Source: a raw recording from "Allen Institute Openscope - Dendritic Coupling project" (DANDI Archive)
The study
The authors record two depths of mouse visual cortex at once, one aimed at distal apical dendrites and one at cell bodies, while mice see learned visual patterns that are sometimes violated. The collection was made to test predictive coding ideas about dendrite-soma coupling.

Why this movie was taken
It is one of many recordings, not chosen for what it shows, and may be uneventful. Awake head-fixed female mouse 621603 (Rbp4-Cre;Camk2a-tTA;Ai93, 173 days), free to run on a wheel; primary visual cortex. Two-photon GCaMP6f in layer 5 pyramidal neurons; brightening reports calcium rises. Left: nominal 35 µm, apical dendrites. Right: nominal 355 µm, cell bodies. Contrast is fixed but set separately per panel; a bright cell can ghost at the same spot in the other panel. Gabor sequences (four 0.3 s images, 0.3 s blank, every 1.5 s) run throughout; pattern-violating ones at 7.9-13.6 and 37.9-43.6 s. Mean running speed is 31, 16 and 15 cm/s in the first three 2.2 s bins, then near 0. Motion-corrected and denoised by the authors; three raw frames averaged, about 0.28 s per frame, so single images are barely resolved. Short excerpt, 0-44.41 s; scale not recorded; orientation uncertain.

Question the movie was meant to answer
How does calcium activity in each plane vary over time, and does it relate to regular or violating sequences or to running?

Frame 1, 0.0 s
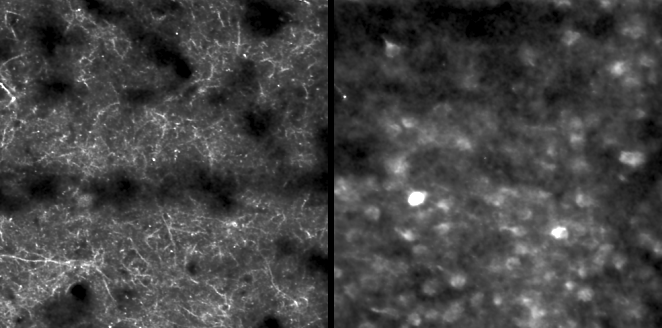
Layer 5 pyramidal neurons span the cortical depth: the soma collects input through its basal and proximal dendrites, while an apical trunk climbs to a tuft just beneath the pia, where, in other work, feedback from higher areas, thalamic input and neuromodulation converge. Tuft inputs can trigger dendritic calcium spikes that promote bursting, and somatic spikes can back-propagate upward, so the two compartments may act together or separately. GCaMP6f reports calcium in both, and the experiment asks whether expected and violated Gabor sequences shift that balance. The two planes need not contain parts of the same cells.

The mouse is running fast now, a state that in other studies raises visual cortical activity. In the superficial plane, fine tuft branches and punctate spots, perhaps spines or dendrites in cross-section, form a dense mesh interrupted by unlabelled gaps that are probably blood vessels and their shadows. A few thicker branches stand out, with one arbor fanning from a long process. In the deep plane two somata are far brighter than their neighbours, most of which are dim, some ring-shaped because the indicator is largely excluded from the nucleus. The bright pair may be firing, but one frame cannot separate high calcium from heavy expression or a filled, unhealthy cell.

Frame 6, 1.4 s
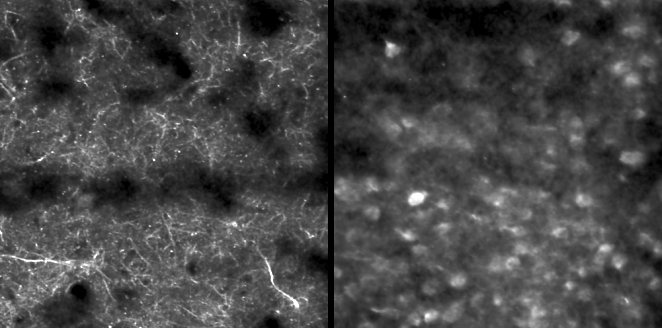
Layer 5 neurons and tuft branches fire brief, overlapping calcium events during running and regular sequences: about eight cells are bright at 0.6 s, while most neighbours stay dim. In the deep plane, one of the two brightest somata falls almost to its neighbours' level within about a second. That was therefore the tail of a calcium transient, which argues against the earlier idea of a filled, unhealthy cell there. The other dips by 1.1 s and is brighter again at 1.4 s, so it too is probably firing. A ring-shaped soma peaks near 0.6 s, then fades, and another peaks near 0.8 s. These fast decays suit GCaMP6f reporting short spike bursts.

In the tuft plane, several segments around a dark gap light together at 0.6 s and fade, probably branches of one tuft sharing a dendritic or back-propagated spike. A long, curved branch then brightens by 1.1 s and is stronger at 1.4 s. The stem of the fanning arbor, far across the field, rises more weakly in the same two frames and its forked end less still, so these processes may belong to one wide tuft or to neurons driven together. No soma can be matched to them, and less than one full stimulus cycle cannot link them to particular Gabors.

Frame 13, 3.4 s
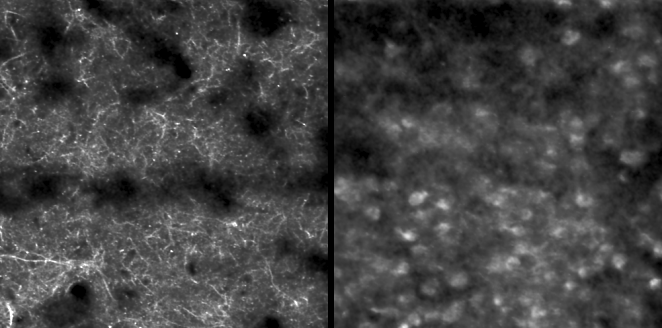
Layer 5 neurons keep taking turns: most calcium rises last about a second or less, so the active set of cells and branches turns over within this interval. The brightest soma in the deep plane holds its recovered level until 1.7 s, then falls to its neighbours' level by 3.4 s. A second rise followed by full decay means at least two bursts and rules out a permanently filled, unhealthy cell. A second bright soma fades mostly after 2.2 s, while others flare at 1.7 s, 2.2 s and from 3.1 s.

In the tuft plane, the long curved branch and the fanning arbor's stem fade together by about 2.0 s, two separate segments brighten at 1.7–2.0 s and subside, and another lights from 3.1 s. Most rises stay confined to a few processes, as expected if individual tufts, or parts of them, are activated separately. Running roughly halves from 2.2 s and the number of active cells falls by more than half, which fits less drive at lower speed, but new events continue, so these decays do not show a complete shutdown. Violations have not begun.

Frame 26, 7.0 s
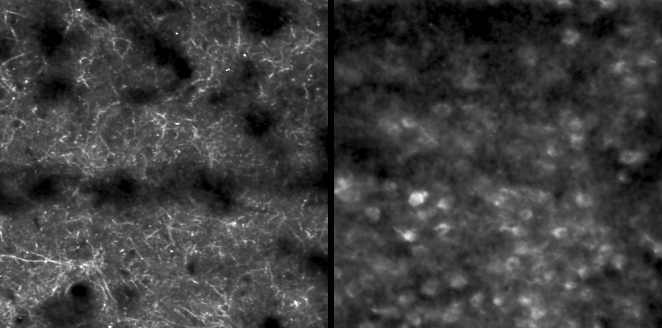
Layer 5 somata keep firing in brief bursts while the tuft plane stays comparatively quiet. One soma at the field edge is bright at 4.5–5.0 s, another flares at 4.5 s, and a third at 5.0 s. Around 5.9 s at least four separate cells are active, two of them in a region that had been dim, so weak resting fluorescence does not mean a silent cell. Both somata that were brightest at the start now fire again: one is among the 5.9 s group, and the other, quiet since about 3.6 s, refills abruptly at 6.1 s, peaks at 6.4 s and has lost more than half of that rise by 7.0 s. Repeated bursts with full recovery between them suit healthy, strongly active cells.

In the tuft plane, the process lit at 3.4 s is dark by 3.9 s, and two short neighbouring segments flash at 5.0 s. The fanning arbor, whose stem rose at 1.4 s, hardly changes here, so most of its steady brightness probably reflects dense labelling or thickness. Diffuse deep-plane signal dims by about a tenth from 5.0 to 7.0 s, which probably means less neuropil calcium. Running stops only around 6.6 s, too late to explain the start of these decays, and violations are still ahead.

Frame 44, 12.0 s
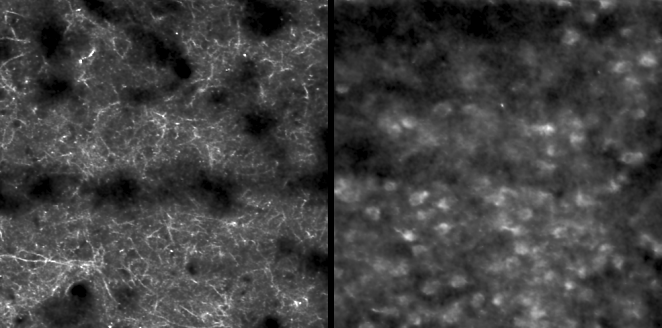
Layer 5 neurons continue to fire in small, changing groups after running stops, so their activity does not depend on locomotion. The soma that burst at 6.4 s is still decaying at 7.8 s, and several others flare at 7.5 s, just before violations begin. The clearest change comes at 8.9–9.2 s, when about seven separate somata are bright together. One ring-shaped cell near the field edge becomes brighter across most of its profile; the group is already fading at 9.5 s and mostly gone by 10.3 s. That suggests brief spike bursts with shared timing, but most neighbours do not join.

The tuft plane shows no matching widespread rise; one short segment above the large vessel gap lights at 9.2 s. At 12.0 s a short tuft segment lights strongly, while an elongated soma, previously faint, brightens in the deep plane. Nothing shows that they belong to one neuron.

Violations began at 7.9 s, so the cluster starts about 1 s into the first violating sequence. In earlier work with this design the fourth image, shown from 0.9 s, is the unexpected one [PMC10860604], so visual drive or mismatch could contribute. However, the deep plane also brightens at 10.6 and 12.0 s, once per sequence and more weakly, which looks more like a rhythm tied to the sequence than a response to one surprise.

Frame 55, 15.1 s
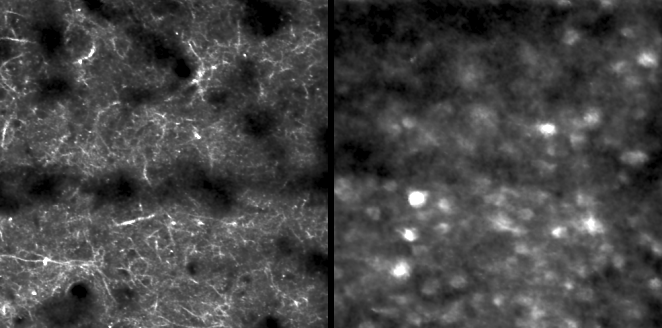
Layer 5 now moves from scattered events to its strongest joint activity so far, in both planes. At 12.6 and 13.1 s single somata take turns, and at 13.7 s about five rise together late in the last violating sequence. At 14.5 s two somata flare, one for the second time after a smaller rise at 13.4 s, and both are fading by 15.1 s, when a different group of about a dozen cells is bright. The soma that burst at 0.0 and 6.4 s turns from a ring into a filled disc again, probably from a strong burst, though the display is clipped there.

The tuft plane, quiet at 14.0 s, lights separate long branches at 14.5 s and many others at 15.1 s, including several around a vessel gap. Branch-wide signals suggest dendritic or back-propagating spikes. The short tuft segment and elongated soma active at 12.0 s brighten together again, so the earlier pairing gains some support, but many other processes are active too.

Violations ended at 13.6 s, so this surge accompanies the first regular sequence, without running. It peaks about 1.2 s into that sequence, near the same point as the 8.9 s cluster and the 13.7 s group, so ordinary sequence drive could set its timing. Its unusual size could reflect return of the expected pattern, an internal state change or chance.

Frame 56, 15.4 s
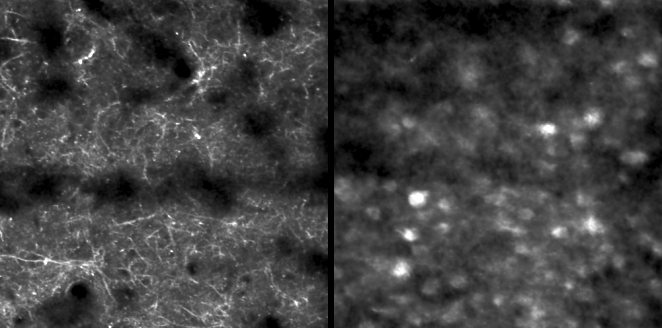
The joint surge is already breaking up, and much of the tuft plane is falling back before the brightest layer 5 somata do. Within about 0.3 s, the straight tuft segment below the large vessel gap drops close to its surroundings, and a process above the gap and another at the field edge also fade. This suggests a brief dendritic calcium event that has ended. Thin dendrites usually clear calcium quickly because of their high surface-to-volume ratio. One short, curved branch stays bright, so the decay is not uniform.

In the deep plane, the two most intense somata persist, through either continued spiking or slow decay; clipping would hide a modest fall. An elongated, oblique profile and a soma near the field edge dim, while another soma brightens, so recruitment has not stopped. Several processes and cells fade together, so shared timing alone cannot match a tuft branch to a soma. The surge was brief, which argues against a sustained state change at the return of regular sequences.

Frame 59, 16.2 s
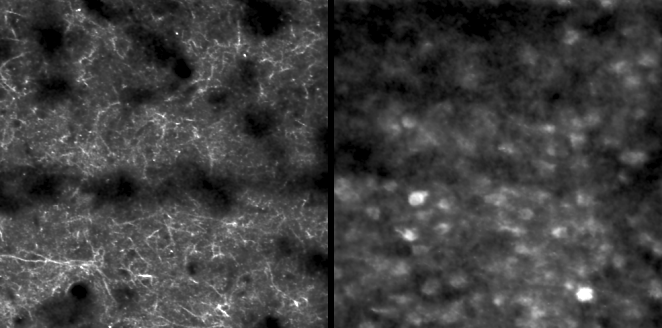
The joint surge gives way to a fresh, more selective event. Between 15.6 and 15.9 s, one layer 5 soma that had been a faint ring flares into a clipped disc and stays there at 16.2 s, probably after a strong spike burst. Several tuft segments light at 15.9 s too. Two dim within about 0.3 s, while a short straight segment and a branched one remain bright. They are branch-shaped and offset from the soma, which argues against a ghost. A burst back-propagating into its own tuft could explain the match, but so could separate neurons driven together.

The earlier active group has largely switched off. The curved tuft branch fades by 15.6 s, and several deep somata fall close to their neighbours. One intense soma decays unevenly, with a small new rise at 15.9 s before its rim emerges at 16.2 s, so it probably adds further spikes to a slow decay.

The new event comes about 0.5 s into the second regular sequence, without running, but one occurrence cannot establish visual drive.

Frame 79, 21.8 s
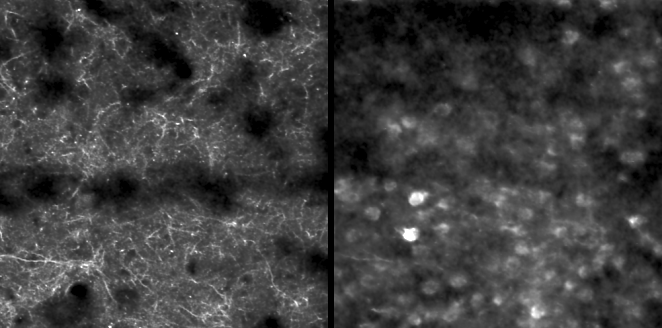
Layer 5 returns to rotating activity that keeps time with the stimulus. The tuft segments that flared at 15.9 s are nearly dark by 16.5 s and their candidate soma by about 17.3 s, which fits faster clearance from thin dendrites but does not show that they are one neuron. At 17.0–17.3 s a neighbouring soma is bright and several short tuft segments light with it. At 18.2 s two more somata flare, one elongated at the field edge, while the tuft plane is quiet. Their spikes may not invade the tuft strongly, or their tufts may lie outside this plane.

After a lull at 19.0 s, one tuft segment beside the large vessel gap and a thin process along the fanning arbor's stem flash at 19.6 s and are gone by 20.1 s. The long-lasting soma refills at 16.5 s, decays, and refills at 20.9 s, so it fires in repeated episodes. A nearby soma rises with it and clips from 21.5 s. The faint line in the deep plane matches the superficial arbor's position and is probably a ghost.

Over the fourteen sequences so far, average fluorescence in both planes rises and falls about once per 1.5 s, highest around the fourth image and the blank. The rise is larger where labelling is brighter, so it is not uniform stray light and probably reflects visually driven calcium. It continues without running or violations.

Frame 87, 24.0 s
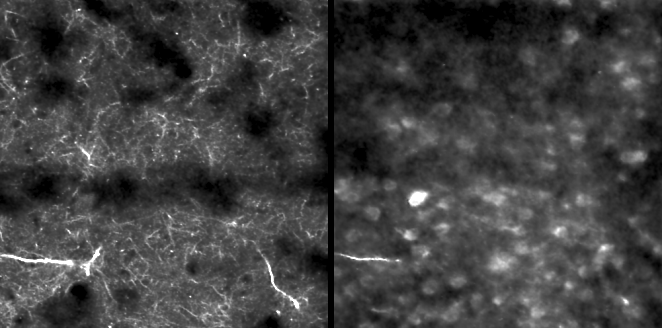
A strong calcium event has spread along whole tuft dendrites, the clearest dendritic activation so far. At 23.7 s the long stem of the fanning arbor and its forked end light together with a distant curved process, and both brighten further by 24.0 s. The same processes rose together, more weakly, at 1.1–1.4 s. This repeat makes one wide tuft more likely than chance: in sparsely labelled layer 5 neurons, sibling tuft branches are almost always active together [PMC6974354]. Two co-driven neurons remain possible. Most of the fine fan stays dim, so it probably includes other neurons' dendrites. The deep-plane line brightens in step, confirming the ghost.

The elongated soma brightens alone at 22.3 s, without the short tuft segment that joined it at 12.0 and 15.1 s. Of the two somata bright at 21.8 s, the clipped one fades over about 2 s. The other dims until 23.7 s, then flares at 24.0 s, too late to explain the stem's onset by back-propagation, though a short tuft branch lights with it. Regular sequences continue without running, so neither violation nor locomotion is required.

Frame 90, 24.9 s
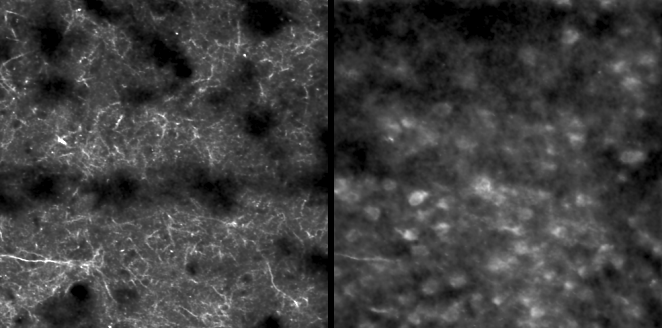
The large dendritic calcium event ends without renewing itself: the fanning arbor's stem, its forked end and the distant curved process all decay together from 24.0 s. The fork and curved process fall furthest by 24.6 s, while the thick stem stays brighter at 24.9 s. Larger-diameter dendrites probably clear calcium more slowly, though clipping hides the stem's true peak. Shared rise and shared decay, now in two separate events, fit one neuron's tuft but do not prove it.

The soma that flared at 24.0 s is already a dimmer, ring-edged profile by 24.6 s, and the short tuft branch that lit with it has mostly gone dark. The match is weak, because the same soma flared at 15.1, 16.5 and 20.9 s without a clear rise in that branch, apart from a faint one at 17.0 s. Spikes can fail to reach the tuft, so a link is not excluded.

New activity appears elsewhere. A compact tuft segment brightens from 24.6 s and another short one lights at 24.9 s, while a blurred deep profile rises, probably a soma partly out of focus. The small deep spot that matches the compact segment is probably its ghost. Regular sequences continue without running.

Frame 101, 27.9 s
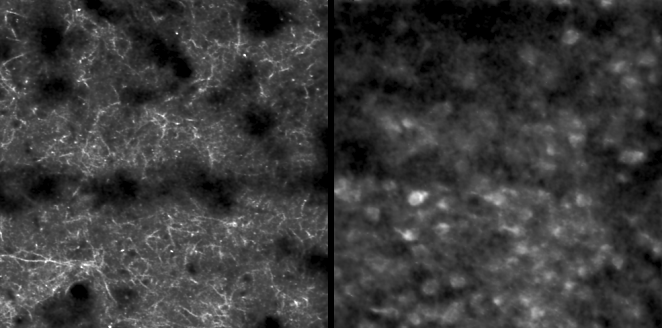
Layer 5 activity shifts toward the cell bodies, building to a joint somatic event at 27.1 s with little tuft activity. Both short tuft segments and the blurred deep profile active at 24.9 s have faded by 25.4 s, and the fanning arbor's stem keeps decaying. One soma clips at 26.0 s and is near its earlier level by 26.8 s. The ring-edged soma above it flares at 26.3 s, dips, then refills at 27.1 s as about five others light in the same frame, two of them clipped and one at the field edge. Most fade strongly by 27.9 s. The rise comes about 1.2 s into a regular sequence, the point at which earlier clusters appeared, which again suggests shared visual drive.

No long tuft branch lights with these bursts; a short segment above the large vessel gap and a few puncta do, at 27.1 s. That segment also lit at 9.2 s, both times with the field-edge soma, but the soma fired at 13.7 and 18.2 s without it. In other work about 40% of layer 5 somatic transients fade before reaching the tuft [PMC6974354], so a one-sided link is plausible, though several somata were active both times.

Regular sequences continue without running, so this soma-dominated phase needs neither violation nor locomotion.

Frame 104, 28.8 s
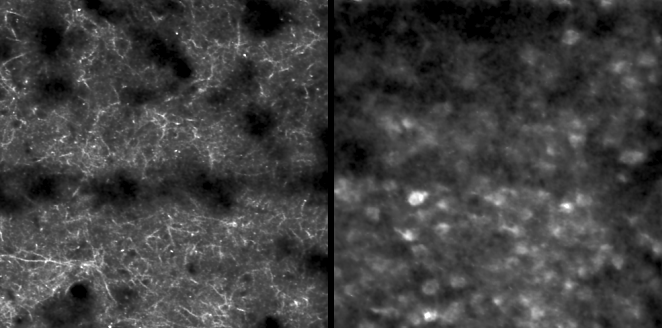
Three separate layer 5 somata now fire nearly together, extending the soma-dominated phase. Little changes until 28.2 s, but by 28.5 s the ring-edged soma has refilled toward a disc, a small soma across the field that had also fired at 27.1 s flares again, and another lights near the lower field edge. All three are still bright at 28.8 s. The ring-edged soma was dimming, so this is probably a new burst on residual calcium, supporting repeated firing. The diffuse deep-plane signal also rises by almost a tenth in one frame, although few other somata flare, so weak or out-of-focus activity is widespread beneath the selective strong bursts.

No tuft branch brightens clearly with them. Back-propagation may be weak, or their tufts may lie outside the superficial plane. For the ring-edged soma, this again weakens the proposed match with a short tuft branch.

The onset falls about 1.1 s into a regular sequence, without running. All three cells have tended to start firing at about this point in earlier sequences, so visual drive by the later part of the pattern is a better explanation than coincidence. Which image matters cannot be resolved, because calcium lags spikes and frames are 0.28 s apart.

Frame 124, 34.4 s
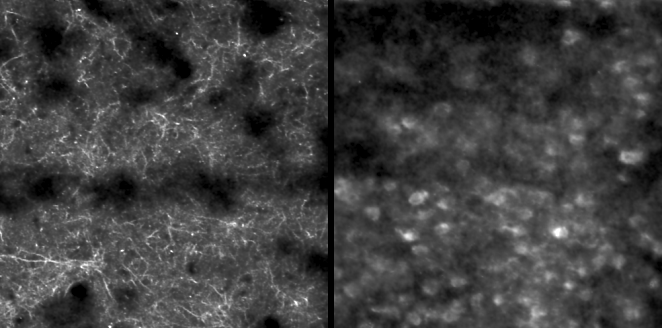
Layer 5 falls back to sparse, rotating firing. The three co-active somata have largely faded by 29.6 s, so their alignment was brief. The ring-edged soma then stays a dimmer ring through 34.4 s, apart from a small rise at 31.6 s, which looks like its resting state (cytoplasmic indicator around a darker nucleus) rather than continued bursting.

New events recruit different cells. A blurred soma in the dim upper region lights at 29.6 s and is gone by 30.7 s. One soma with a short process clips at 31.6 s with a small soma across the field following at 31.8 s, and two others rise at 32.4 s as the first returns near its earlier level. After a lull at 33.5 s, a compact soma clips at 34.1 s and is decaying at 34.4 s, as a ring-shaped one at the field edge begins to rise.

The tuft plane shows only brief, short signals, at 29.6–29.9 s and 33.5–33.8 s, and no clear partner for the 31.6 or 34.1 s bursts. The short segment once paired with the elongated soma lights at 29.9 s while that soma stays dark. Since nearly all tuft events are also visible in the soma of the same neuron [PMC6974354], this argues against that pairing. Regular sequences continue without running.

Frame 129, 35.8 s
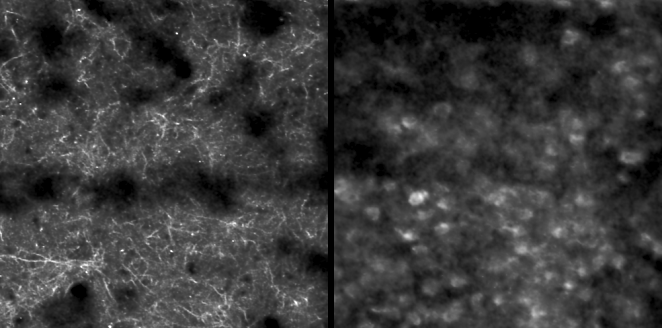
The ring-edged layer 5 soma bursts again from its apparent resting state: it flares into a clipped disc at 34.9 s, stays clipped at 35.2 s and is a dimmer ring by 35.8 s. The return to a ring within a second supports the earlier view that the ring is its low-calcium state. The compact soma and field-edge soma from 34.4 s decay as it rises, the latter after peaking at 34.6 s, and a blurred soma in the dim middle region also rises at 34.9 s and fades quickly.

In the tuft plane, a branch and nearby spots at the field edge light at 34.9 s, with the burst, but have mostly faded by 35.2 s. Fast clearance from thin dendrites could explain the mismatch, but so could separate neurons. A different short branch lights at 35.2–35.5 s, without a clear somatic partner. The tiny deep-plane spot matches a tuft punctum and is probably its ghost.

Regular sequences continue without running, so this is still rotating activity before the next violations.

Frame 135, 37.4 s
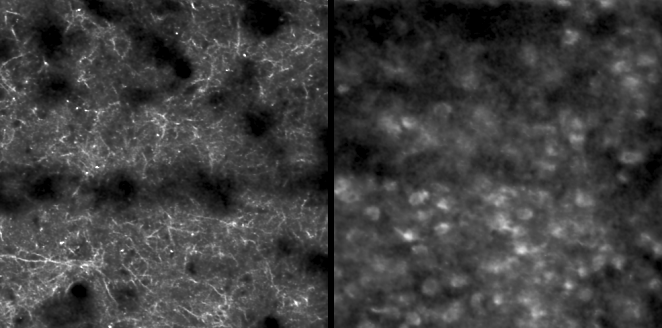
The ring-edged layer 5 soma recovers from its burst while other cells and one tuft branch take brief turns. It fades steadily from 35.8 s and shows a darker center again by 36.9 s, which again fits slow somatic clearance after firing.

In the deep plane, a blurred clustered profile brightens at 36.0 s and drops by 36.3 s, a small soma peaks at 37.1 s, and diffuse patches beside it rise at 37.4 s, probably out-of-focus somata or local neuropil.

In the tuft plane, a long branch just below the large vessel gap lights along much of its length at 36.6 s and is almost gone by 36.9 s, as expected for a brief dendritic or back-propagated spike. A ring-shaped soma in the dim middle region brightens modestly at about the same time, a weak coincidence rather than a match. By 37.4 s scattered puncta and a short segment at the field edge light, perhaps as local synaptic or single-branch calcium.

Violations begin at 37.9 s, so this late activity precedes them.

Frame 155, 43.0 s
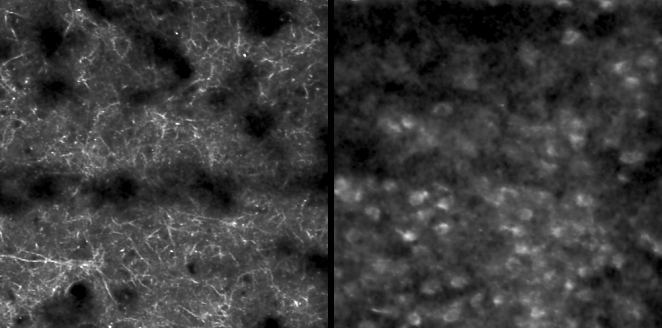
Layer 5 keeps firing in brief, rotating groups through the second violation block, with no widespread or sustained response. The diffuse deep-plane patches that rose before the block peak at 37.7 s, are still bright at 38.3 s, when another blurred spot has joined them, and have largely faded by 39.4 s. Because their rise began before the violations, it cannot have been triggered by them. Different somata then take turns: two near the field edge at 39.4 s, several widely spaced cells at 40.2–40.5 s, and the ring-edged soma, near clipping, at 41.1 s, which falls by 42.2 s.

In the tuft plane, a thick process from the fanning arbor lights at 39.1–39.4 s while the long stem barely changes, then dims by 40.2 s. This supports separate neurons' dendrites in the fan, although branch-restricted activation is possible. Short segments elsewhere light at 41.1 and 42.2 s, without clear somatic partners.

Both planes are quiet at 43.0 s, within the fourth violating sequence. The 8.9–9.2 s cluster has no counterpart as large here, and fewer cells are active than in the first block, which weakens a consistent mismatch reading.

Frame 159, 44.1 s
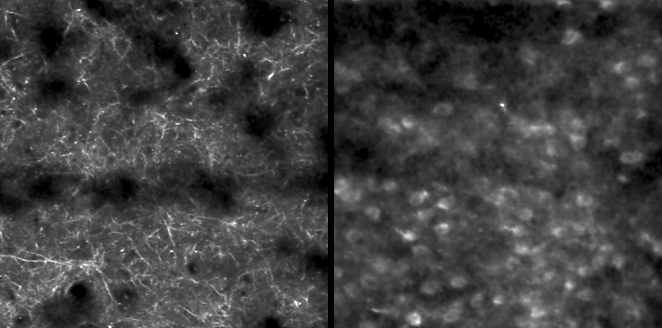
The two planes end with small, separate layer 5 events rather than a joint surge. Two widely separated somata flare at 43.3 s and fade by 43.6 s, too brief to be more than short spike bursts. A punctum in the deep plane then brightens clearly from 43.6 to 43.9 s and stays bright at 44.1 s, with a short tail. The same punctum had lit at 11.5–12.0 s, so it is a recurrently active structure, and nothing brightens at that spot in the superficial plane, which argues against a ghost. It may be an apical trunk or other dendrite cut in cross-section. A diffuse, elongated patch near it brightens mainly at 44.1 s and overlaps the elongated soma, which also rose just after the punctum at 12.0 s; that soma has fired at other times without it, so a link is only possible. A soma near the lower field edge is also brighter from 43.9 s.

In the tuft plane, one short segment lights at 44.1 s, without an identifiable soma. Violations ended at 43.6 s; after the first block the surge began about 0.9 s and peaked 1.5 s later, so the recording is too short to show whether it recurs here.

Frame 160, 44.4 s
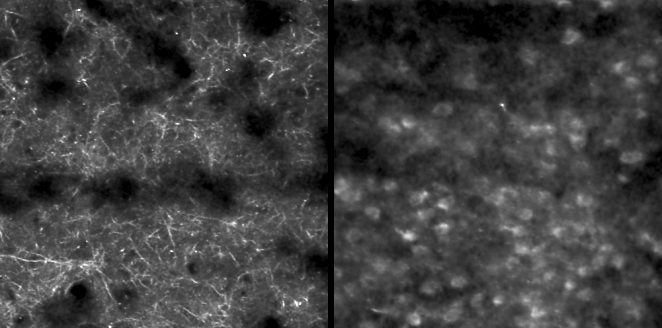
The last small layer 5 events are already fading, and no joint surge follows. In the tuft plane, the short segment lit at 44.1 s falls back toward its surroundings within about 0.3 s, as expected if a thin dendrite clears a brief calcium rise quickly. In the deep plane, the soma near the lower field edge dims too, probably after a short burst.

The deep punctum and its tail are smaller and slightly dimmer but still stand out, which fits a decaying calcium signal in a small process, perhaps an apical dendrite. The patch beside it loses some of its diffuse glow while two compact spots remain, so it may include out-of-focus cells or processes as well as neuropil. Their overlapping time courses do not show that they are connected.

This is only 0.8 s after the violations ended, so the excerpt stops just before the delay at which the earlier surge appeared. Across the recording, sparse firing occurs with and without running and in both sequence types. It is paced by the stimulus: both planes brighten about once per 1.5 s sequence, most around the fourth image and the blank, but violating sequences do not produce a consistently larger rise than regular ones.

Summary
Layer 5 pyramidal neurons combine basal and proximal input at the soma with tuft input near the pia. Dendritic calcium spikes or back-propagating bursts can couple the two compartments. GCaMP6f here showed mostly sparse, changing activity: individual somata and tuft branches rose and usually faded within about a second, during running and after it stopped near 6.6 s. Beneath these events, both planes brightened about once per 1.5 s Gabor sequence, most around the fourth image and the blank. About seven somata brightened together at 8.9–9.2 s, during the first violating sequence. Both planes were most jointly active at 14.5–15.1 s, after regular sequences resumed, and this broke up within about a second. A more selective soma-and-tuft event followed at 15.9–16.2 s. At 23.7–24.0 s the fanning arbor's stem, its forked end and a distant curved process lit together, repeating a weaker joint rise at 1.1–1.4 s. From 26.0 to 28.8 s somata burst, six of them together at 27.1 s, while the tuft stayed mostly quiet. Sparse activity continued through the second violations and was fading at 44.4 s.

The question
Largely. Activity varies as brief, selective events with occasional clusters, and it does follow the sequences. Plane-average fluorescence has a clear rhythm at the 1.5 s sequence period, about ±3% of the displayed signal in the deep plane and ±1% in the tuft plane, peaking about 1.3 s after sequence onset. New somatic rises are also most frequent 0.9–1.2 s into a sequence. The rhythm is absent at this period in a natural-movie recording from the same mouse, weaker in another Gabor recording from it (clear only in the deep plane), and present at a different phase in another mouse; it is larger where labelling is brighter, which argues against uniform stray light. Calcium lag and 0.28 s frames prevent assigning it to one image. Violations add nothing consistent: the late-sequence rise was similar in eight violating and sixteen regular sequences without running, and the 8.9 s cluster did not recur at that size in the second block. The largest surge came in the first regular sequence after violations; the excerpt ends too early to test for a repeat. The deep plane was much busier in the first 2.2 s, at the fastest running, than in most later bins, but not clearly so at 15–16 cm/s. One running period cannot separate speed from time, and firing continued without running.

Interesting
1. The fanning arbor's stem and fork rose with a distant curved process twice, at 1.1–1.4 and 23.7–24.6 s, while most neighbouring dendrites stayed dim. In sparsely labelled layer 5 neurons sibling tuft branches are almost always co-active [PMC6974354], so one wide tuft is likely, though two co-driven neurons are possible. Test: correlate them over the full recording and trace both through a structural stack.

2. One soma burst repeatedly, near 0, 6.4, 15.1, 16.5, 21.2, 24.0, 27.1, 28.5, 34.9 and 41.1 s, returning to a ring in the longer gaps, so it is a healthy, very active cell. Most of its rises began 1.0–1.25 s into a sequence, and three other somata kept to a similar time. Confidence in its identity is high; in its visual drive, moderate. Test: align its full trace to every image, comparing violating with regular sequences.

3. Strong somatic events at 26.0–28.8 s had little tuft counterpart. In other work about 40% of layer 5 somatic transients fade before the tuft [PMC6974354], which could explain this, but these tufts may also lie outside the plane. Confidence in the cause is low. Test: image the soma, trunk and tuft of sparsely labelled, traced neurons simultaneously.

